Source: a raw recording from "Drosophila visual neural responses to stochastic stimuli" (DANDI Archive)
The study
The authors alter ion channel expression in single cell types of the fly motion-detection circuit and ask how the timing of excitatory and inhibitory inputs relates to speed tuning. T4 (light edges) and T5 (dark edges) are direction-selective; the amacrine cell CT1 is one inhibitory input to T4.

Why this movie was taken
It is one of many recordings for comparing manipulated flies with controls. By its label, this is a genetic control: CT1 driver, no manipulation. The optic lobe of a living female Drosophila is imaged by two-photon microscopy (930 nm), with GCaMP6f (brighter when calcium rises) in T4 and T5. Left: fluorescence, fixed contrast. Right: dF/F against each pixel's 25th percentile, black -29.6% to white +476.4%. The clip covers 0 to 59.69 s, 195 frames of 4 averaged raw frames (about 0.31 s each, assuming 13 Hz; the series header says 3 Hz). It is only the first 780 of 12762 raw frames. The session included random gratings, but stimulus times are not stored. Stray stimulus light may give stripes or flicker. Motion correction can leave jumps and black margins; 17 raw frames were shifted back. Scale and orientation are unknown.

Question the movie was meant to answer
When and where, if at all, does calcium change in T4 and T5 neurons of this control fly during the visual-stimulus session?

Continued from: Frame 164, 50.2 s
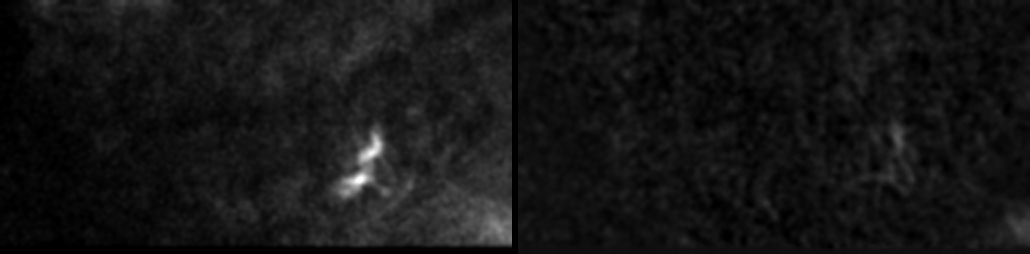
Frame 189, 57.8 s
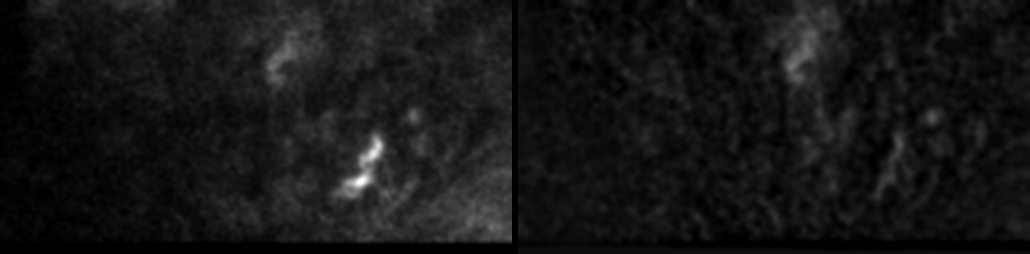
The T4/T5 population stays near baseline for most of this interval, then a group of processes raises its calcium by 57.8 s. A curved, clumpy neuropil patch well away from the brilliant structures, absent at 56.6 s and faint at 57.5 s, now stands out in both raw fluorescence and dF/F, with fainter processes between it and those structures. It lies where the hook-shaped patch opened the 33.2 s episode. Strong or moderate activity began near 12, 24, 33, 45.5 and now 57.5 s, so events recur about every 10 to 12 s. Other control flies follow nearly the same timetable, which suits a shared stimulus sequence better than spontaneous activity. No sweep is visible yet.

Movement in depth still contributes, because bundle strands sharpen at the same step. A round spot like that of 48.0 s appears by 54.2 s, alongside a motion-correction edge strip, and lasts through 57.8 s. This is long for a brief calcium transient, so it is probably a process held in focus.

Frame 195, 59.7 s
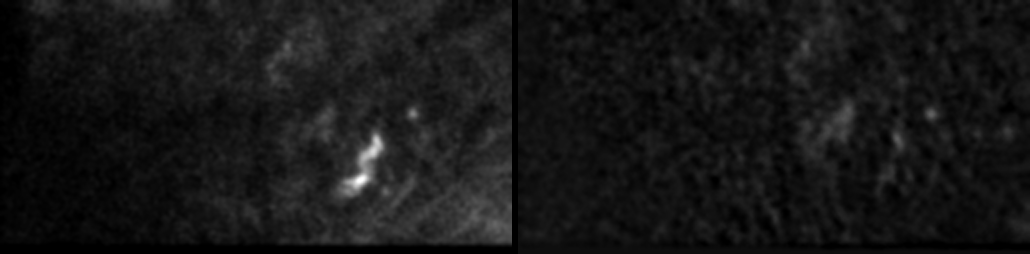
The T4/T5 population ends the clip with a local calcium event in two patches rather than a travelling wave. The curved patch peaks at 58.2 s in both raw fluorescence and dF/F, spreads into a dimmer, wider patch by 58.8 s and is nearly gone by 59.4 s, a decline of about a second that suits GCaMP6f clearance. A second patch, between it and the brilliant structures, is clear by 58.2 s, strongest near 58.8 s and still weakly raised at 59.7 s. It stays in place and recruits no neighbours along the path of the earlier waves. Motion along the other axis of the visual field would excite one set of columns nearly together in this plane and could do this, though that is a guess.

The round spot fades from 58.5 to 59.1 s and then returns, so it was not held steadily in focus. Depth movement may have shaped the curved patch's spread, but the second patch persists throughout, favouring real calcium there. Other control flies are also active near 58 s, so visual drive is likely, although the stimulus is not recorded here.

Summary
T4 and T5 neurons compare light or dark signals from neighbouring points in visual space and report motion direction to the lobula plate. From other work, CT1 is one inhibitory input shaping T4 timing; here it is unmanipulated. GCaMP6f shows mostly near-baseline calcium, broken by travelling waves. A first wave (11.7 to 13.8 s) started far from the brilliant structures, swept toward and past them and left; a weaker one (about 24.0 to 25.8 s) followed the same course. Two stronger waves (33.5 to 35.7 and 45.5 to 47.4 s) ran the opposite way, from the bundle side outward. A hook-shaped patch was active separately at 33.2 s, and two patches rose without travelling from 57.5 s. Four other control flies show waves at nearly the same seconds and in the same order of directions, so a shared visual stimulus, probably moving edges, is by far the likeliest drive. Brain movement in depth also brought other neurites into focus and altered parts of each episode.

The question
The movie answers largely. T4/T5 calcium very probably rises at 11.7 to 13.8, 24.0 to 25.8, 32.9 to 35.7, 45.5 to 47.4 and 57.5 to 59.7 s, in clumpy neuropil beside and beyond the brilliant structures. Within a wave, neighbouring sites peak in sequence and fade where they stand; at 34.2 s two groups are active together. Slow fading of the opening neuropil, the persistent streak and the bundle neurites are better explained by focus. The stimulus is not recorded here, so its identity is inferred, and the movie cannot separate T4 from T5 or measure speed tuning. This short clip, without quantified manipulated flies, cannot test CT1's role.

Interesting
1. Opposite sweeps used neighbouring strips of neuropil with little overlap, while sweeps in the same direction shared a strip. From other work, T4/T5 terminals preferring different directions lie in adjacent lobula plate layers (PMC5047565), so these are probably two of those layers. Confidence: moderate to high for the separation, moderate for the anatomy. Test with layer markers and edges of known direction.

2. Activity recurred about every 10 to 12 s, and other controls kept nearly the same timetable. One laboratory starts T4/T5 recordings with light and dark edges in four directions (PMC13211874); a similar sequence would explain two sweeps each way, with the weaker of each pair perhaps the other polarity. Confidence: high for visual locking, low for polarity. Test by aligning the frames to recovered stimulus times.

3. One small streak fired briefly at 0.3 to 0.6 s, then stood out on and off from 13.5 to 24.3 s, long after neighbouring signals fell. It could be a terminal with sustained input, or simply a process held in focus; it vanished as the focal plane shifted. Confidence in sustained calcium: low. Test with fast volumetric imaging and a co-expressed calcium-insensitive red marker.

